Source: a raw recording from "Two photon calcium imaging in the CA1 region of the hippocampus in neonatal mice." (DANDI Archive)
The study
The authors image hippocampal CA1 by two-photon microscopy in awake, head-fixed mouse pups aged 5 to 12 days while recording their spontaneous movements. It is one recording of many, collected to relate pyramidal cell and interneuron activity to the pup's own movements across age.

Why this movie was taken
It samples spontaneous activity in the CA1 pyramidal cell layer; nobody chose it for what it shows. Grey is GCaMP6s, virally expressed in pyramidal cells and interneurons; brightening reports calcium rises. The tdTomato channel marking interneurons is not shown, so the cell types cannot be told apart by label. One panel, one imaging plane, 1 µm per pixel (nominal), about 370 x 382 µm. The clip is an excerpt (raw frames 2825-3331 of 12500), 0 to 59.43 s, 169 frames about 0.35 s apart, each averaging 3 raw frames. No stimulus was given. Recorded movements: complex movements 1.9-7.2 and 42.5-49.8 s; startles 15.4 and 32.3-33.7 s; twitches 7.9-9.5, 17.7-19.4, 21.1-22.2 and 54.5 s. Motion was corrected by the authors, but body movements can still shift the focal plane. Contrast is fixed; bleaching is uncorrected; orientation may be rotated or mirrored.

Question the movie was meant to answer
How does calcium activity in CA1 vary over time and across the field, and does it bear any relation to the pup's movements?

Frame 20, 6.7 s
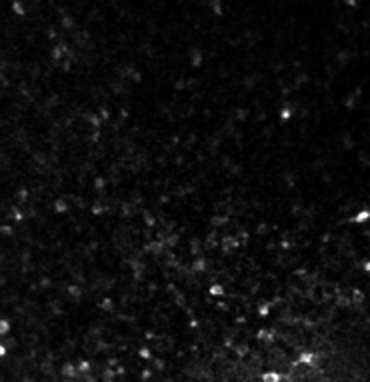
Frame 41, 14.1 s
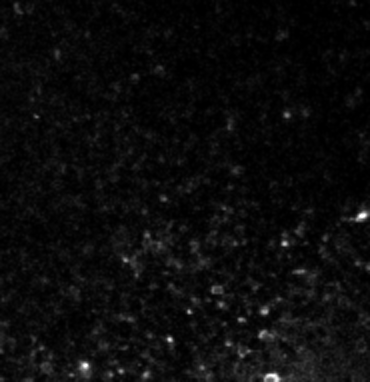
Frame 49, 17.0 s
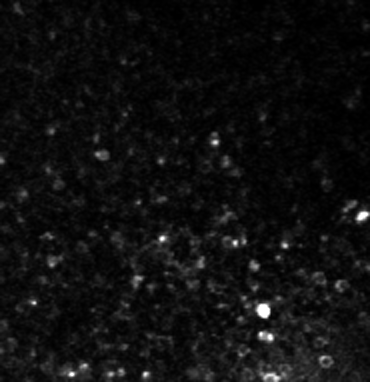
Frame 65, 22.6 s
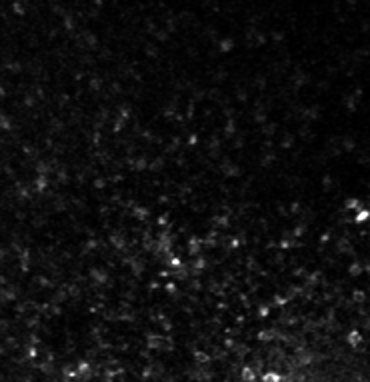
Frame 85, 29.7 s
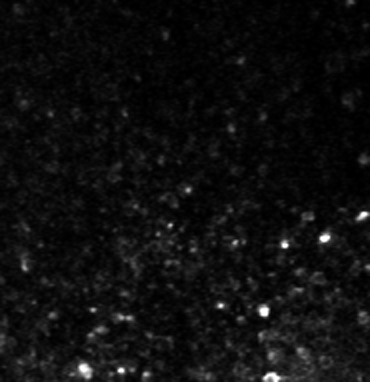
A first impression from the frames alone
The same three distant cells are lit together late in both complex movements. Seen: at 6.7 s a sparse-half soma and two margin cells are bright. The same three positions are bright together again at 45.6-47.4 s, and two of them linger to about 49 s. Both episodes come several seconds after movement onset (1.9 and 42.5 s), after most surge cells have faded. None is prominent at the 3.2 or 34.0 s surge frames. Each can also light without the others: the sparse-half soma at 14.1-15.2 s, one margin cell at 40.7 and 59.4 s. The notes treat them as unrelated single cells. Inference: CA1 may hold a late-movement group, distinct from the early surge, driven by sustained feedback or by a state late in a movement bout. The border rim cell is a ring at 6.7 and 47.4 s, so the plane is close to its resting position, which favours calcium over focus. Two of the three are cut by the field edge, so lateral shift remains a rival, and two episodes could coincide by chance.

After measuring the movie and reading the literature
Three cells twice light up during pup movements
In a week-old mouse pup's hippocampus the same three far-apart cells brightened during both long body movements in a one-minute clip, but among 371 active cells this is no more than chance pairing can give, and one of the three also fires at unrelated times.

The deciding tests did not support a late-movement group, and the best one, aligning these cells to all complex movements of the session, cannot be run on this excerpt.

Seen: three distant somata in one P7 field, A (sparse half), B (left margin) and C (right margin), brighten in 2 of 2 complex movements, at 5.7-6.0 s and at 44.2-45.6 s. They rise 119-192 grey levels over medians of 14-56, and only 5-6 in the first surge; between 29 and 36 s they rise 19, 31 and 57. Traces are unrelated to local image similarity and the lit spots barely move, so these are probably calcium transients.

The timing is looser than written. Onsets are about 4 s into bout 1 but 1.7-3.1 s into bout 2, within its first half. C starts in the frame where the field mean peaks, and in bout 1 all three join a second field-wide rise. C has fallen below half-maximum by 46.3 s.

The grouping fits chance. Of 371 active cells, 6 are late in both bouts against 3.3 expected. Distant triplets that coincide twice number 9 against 18 by shuffle, or 1 against 0.15 for long events (p=0.10). The A-B correlation of 0.82 looked notable, but 133 distant pairs do as well and shifted traces reach 0.93. C fires alone at 40 and 58 s, and at its position in a sister session without complex movement. In another P7 pup with several long movements, 0 cells were late in both of the longest, a weak test. Similar triplets occur in three movies without two complex movements.

Evidence the other way: long events recur in 3 cells against 0.73 expected, p about 0.02, though after post hoc choices; the triplet test would find a real three-cell group only 15% of the time; and one P9 movie shows 6 distant triplets against 0.71 expected, so recurring sets may exist without being tied to two long movements.

Could the processing produce it? Averaging three raw frames blurs time to 0.35 s but cannot create transients lasting seconds. Trimming the edges cuts B and C, so residual motion is a worry, tested and not seen. Excerpting matters most: two bouts in 507 of 12,500 raw frames let coincidence look like a rule.

The nearest opened paper is the source: movement-associated cells and onset-centred averages, with no within-bout timing in the passages read. Pup CA1 motifs and near-random recruitment are reported elsewhere. Cause, cell type and mechanism are untested. I put ordinary recruitment at about 85% and a real pair or group at about 10%.

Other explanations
(1) A small repeatable pair or group (A, B, perhaps C) engaged by long movement or waking state: about 10%. For: two co-activations at matched somata, no focus link, p about 0.02 for long events. Against: two bouts only, A-B not exceptional after correction, group test not significant, no repeat in 682.
(2) Focus or lateral shift revealing margin cells: about 3%. For: two cells are cut by the edge and the frame jumps at 43.9 s; tile near A is unstable by up to 2 px. Against: no correlation with the focus proxy, stable centroids, and A is not marginal.
(3) Interneurons with sustained movement-linked calcium: untested, red channel not shown. The source paper finds GABAergic cells movement-activated across P5-12, so this would be a known kind. About 2% as the separate cause; overlaps with (1).

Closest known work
Nearest opened: PMC9363116 (passages), same data set. Same: P5-8 CA1 activity rises after movement, individual cells are movement-associated. Differs: onset-centred averages, no within-bout timing. What is left as new is only the unproven idea that some cells come on later in a bout.
PMC9762703 (opened, passages): CA1 two-photon imaging at P3-4, P10-12, P17-19, mostly under nitrous oxide. Same: asks whether cell sets recur; motifs 5.9 per field at P4, 2.5 at P11, near-random recruitment in bursts. Differs: not aligned to movement, other ages.
PMC4995095 (opened, passages): wake-movement feedback is gated in the infant external cuneate nucleus; bears on 'sustained feedback', no CA1 imaging.
PMC10217913 (abstract opening only): somatosensory stimulation evokes early sharp waves; no late cells.
PMC12590872 (abstract opening only): onset and offset ensembles in adult striatum.
Searches for late-bout or movement-end CA1 cells in pups returned nothing matching.

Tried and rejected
- Whole-frame registration found no offset but is blunt, so tile registration was added.
- Independent circular shift of each cell's events gave p 0.0005-0.03 at most settings and 0.20 at the lowest threshold. Rejected as evidence because it destroys the shared movement-locked rate rise.
- A-B as a special pair: dropped after the maximum-over-pairs test.
- Latency rank over 17 cells active in both bouts: rho 0.37, p=0.14.
- Bout 1 late set against other windows: overlap ratio highest near 44 s (1.82), at or below about 1 in most others; few cells.
- Larger surrogate run returned nothing; repeated smaller.
- Sister session: field overlaps (r=0.44 at a 2,-16 px shift, against 0.10 elsewhere) but the plane may differ, so silence at A is weak evidence.

